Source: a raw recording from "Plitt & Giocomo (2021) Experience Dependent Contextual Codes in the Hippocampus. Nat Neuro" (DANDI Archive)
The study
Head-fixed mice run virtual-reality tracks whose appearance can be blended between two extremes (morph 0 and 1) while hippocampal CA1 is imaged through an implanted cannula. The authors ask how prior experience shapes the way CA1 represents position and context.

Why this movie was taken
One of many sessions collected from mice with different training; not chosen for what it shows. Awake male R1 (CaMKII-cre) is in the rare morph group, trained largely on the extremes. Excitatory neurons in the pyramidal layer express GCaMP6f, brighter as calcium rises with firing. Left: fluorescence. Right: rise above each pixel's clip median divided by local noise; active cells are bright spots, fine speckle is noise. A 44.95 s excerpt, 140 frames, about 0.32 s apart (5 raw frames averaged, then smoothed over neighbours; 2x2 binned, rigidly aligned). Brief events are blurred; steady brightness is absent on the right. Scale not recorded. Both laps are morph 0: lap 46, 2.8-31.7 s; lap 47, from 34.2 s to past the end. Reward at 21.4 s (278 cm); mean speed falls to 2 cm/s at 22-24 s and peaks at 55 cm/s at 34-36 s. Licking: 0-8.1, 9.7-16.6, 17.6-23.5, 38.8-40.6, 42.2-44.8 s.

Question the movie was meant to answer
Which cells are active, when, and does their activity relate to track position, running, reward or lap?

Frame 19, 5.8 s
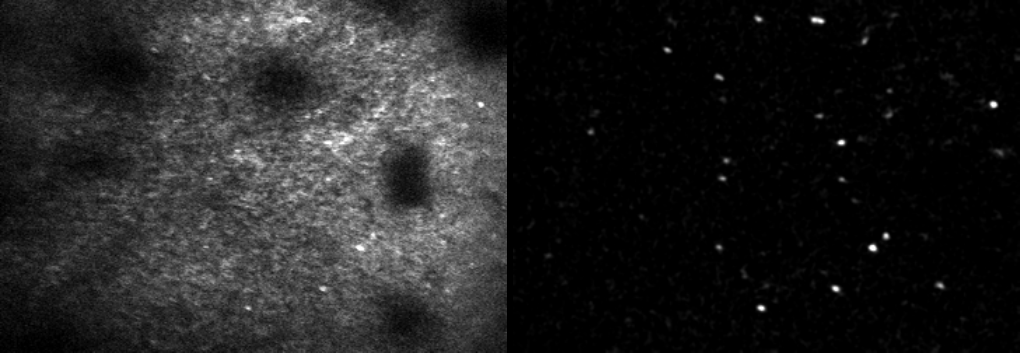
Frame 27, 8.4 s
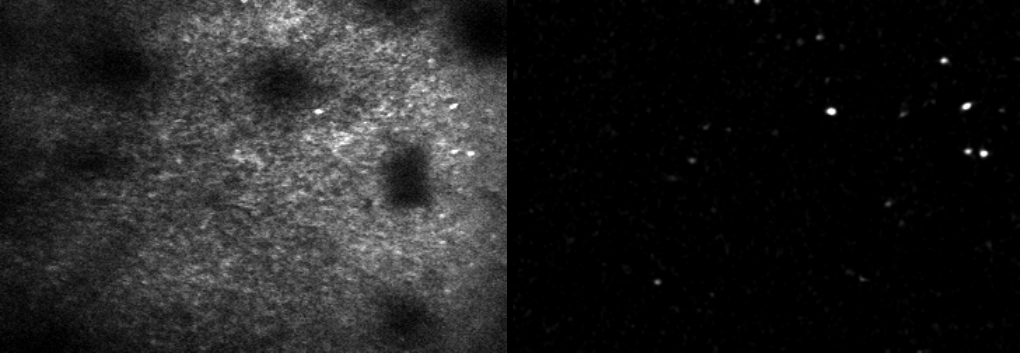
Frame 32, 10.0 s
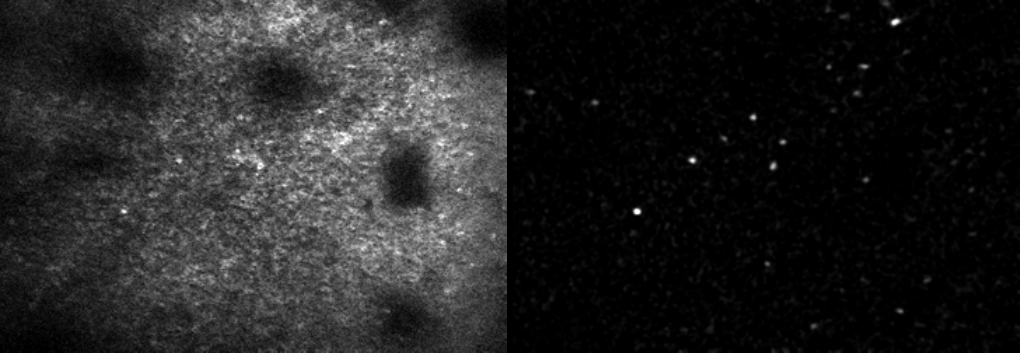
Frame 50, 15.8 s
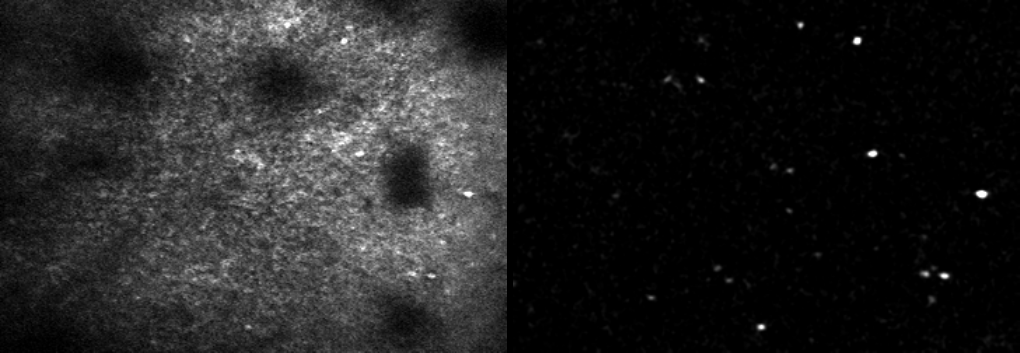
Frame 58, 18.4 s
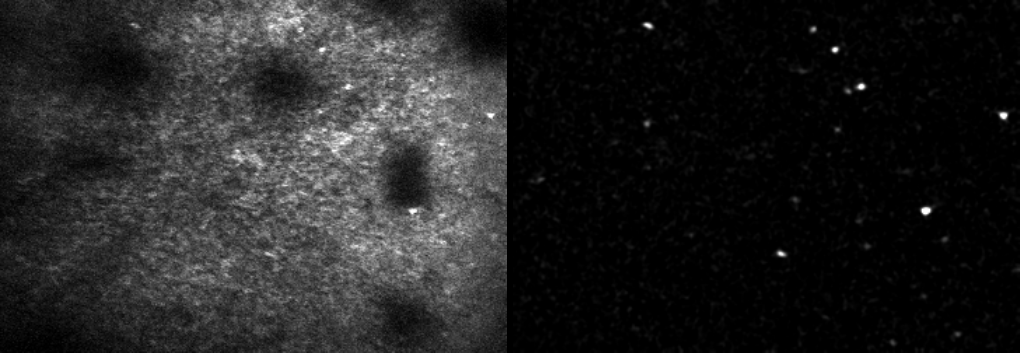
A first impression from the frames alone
Two consecutive laps of the same morph 0 track recruit almost non-overlapping sets of cells. Staggered handover runs through both laps, but the strong cells at a given position are mostly different. The comparison in the summary found 5 of 151 bouts recurring within 25 cm, against 42 of 99 in another mouse analysed the same way, and a chance level of about two. None of the 52 cells active on the lap 47 reward approach was among the 46 active on the lap 46 approach. Sparse turnover therefore persists while the position code is barely shared between laps. Possible causes are low engagement, a change of map between laps, drift, firing paced by something other than position, or a small change of imaging plane. The two laps also differ in speed profile, which confounds the comparison.

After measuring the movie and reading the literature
Two same-track laps share no detectable place code
On two back-to-back runs of the same virtual track, the brain cells that fired at a given place were no more alike than chance, as if the mouse were on two different tracks, whereas three other pairs of same-track runs did repeat.

The needed test comes first because it cannot be run: a lap-by-lap matrix over all morph 0 laps. The excerpt holds one full and one partial lap, so the cause stays open.

What is seen is one lap pair in one recording. On laps 46 and 47, both nominally morph 0, position-matched population correlation is -0.039, at the shift null. Seven of 24 jointly active cells recur within 25 cm, against 4.2 by permutation, p=0.10. No lag or time-warp tested gives a repeat. Idealised planted repeats suggest that more than about 5-10% shared cells would have shown.

The same measurement finds repeats where they exist. All three same-morph pairs in two R2 recordings repeat, two strongly (36 of 39 and 15 of 18 joint cells) and one weakly (17 of 37, r 0.043). A morph 1/0.5 pair in R1's other recording of the same field also repeats, 33 of 35. So the preparation can show a code, and three of the four same-morph pairs seen do.

Two results narrow the first reader's claim. The cell sets are not almost disjoint: 24 of 122 lap 47 cells were active on lap 46, and 8 are shared on the approach. Whether that is chance or below depends on an unknown cell total. And 7 of 24 is ordinary for different-morph pairs (4 of 18, 6 of 20, 8 of 20). The pair therefore looks like two contexts, which fits a map switch or a wrong label as readily as an unreliable code. I put unreliability at 45% and a switch at 35%.

Two arguments failed on checking. Brief bouts at low speed also occur in R2 movies with good repeats. Missing between-lap correlation also occurs in one of 12 comparison pairs.

Could the data handling cause it? Averaging five frames, smoothing and median subtraction are the same in movies that repeat, so they should not erase a code. Excerpting limits the claim to this pair. Mean-image structure across the laps equals that within lap 46, with local shifts under 0.2 px, though one late block is the lowest of any movie, 0.965, and a small focus change was not calibrated. Speed was similar on the approach (12 and 17 cm/s) and correlation stayed nil.

The nearest paper opened, PMC9076532, shows degraded CA1 reliability with preserved activity in disengaged VR mice. What might be new is only that this mouse slowed and licked at reward. The source paper could not be read.

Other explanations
1. Switch between two internally stable maps, or the two laps being treated as different contexts (35%). For: recurrence (7/24) and correlation are like those of different-morph pairs in R1 and R2, including R1's own laps 16/17 (8/20, r -0.023). Against: nothing direct. Two laps cannot separate it from unreliability. Also covers one lap being an outlier.
2. Wrong lap label or misaligned log (7%). A wrong label would produce exactly rival 1. A timing error within the clip is unlikely, since no tested lag or slope repeats. 'Nominal' morph only is recorded.
3. Speed difference (7%). Against: on 195-300 cm mean speeds are 12 and 17 cm/s and r is -0.049; comparison pairs at 24 vs 68 and 43 vs 11 cm/s keep 0.374 and 0.275 (4 and 8-11 frames). Those controls are small and in another mouse.
4. Plane or lateral shift (4%). Against; caveat of uncalibrated sensitivity.
5. Noise detections or processing (2%). Against: 0 negative seeds at z>6 and spot shape equal to movies with repeats.
Cross-session mapping to R1's other movie did not identify which lap is on a familiar map.

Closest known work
Nearest, opened: PMC9076532. Same: head-fixed VR mice, CA1 imaging, unchanged track, stable field, activity level similar while place-field reliability falls on disengaged trials, also after speed matching. Differs: shown over many trials, mice licked less and did not slow at reward; here one lap pair, and the mouse slows and licks. Left as new: only this apparent pairing of reward-approach behaviour with no detectable shared code, in one lap pair.
PMC9636178 (opened): lower reward expectation lowers reliability (0.47 to 0.32) and restructures the map; decoding is poor in the first laps of a novel track. Differs: partial loss, reward withdrawn.
PMC8137926 (opened): CA1 fields form fast in novel tracks (30% on lap 1). Differs: no absence of a code.
PMC9065029 (not opened; abstract): drift over days, context preserved.

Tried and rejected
Bout length against speed, first read as supporting non-spatial firing: dropped, since R2 movies with good repeats show the same 1.05-1.12 s at 5-14 cm/s. Between-lap activity as proof against a context switch: dropped, since 1 of 12 comparison pairs is as low as main. Cross-session mapping in R1: 10% of seeds coincide vs 7% offset null and marginal correlations; the same test in R2 gives 0.23-0.33 in 3 of 4 morph 0 pairs and 0.06 in the fourth. Off-diagonal shuffle null in a check: invalid because of wrap-around. Frequent-morph movies: no same-morph pair.

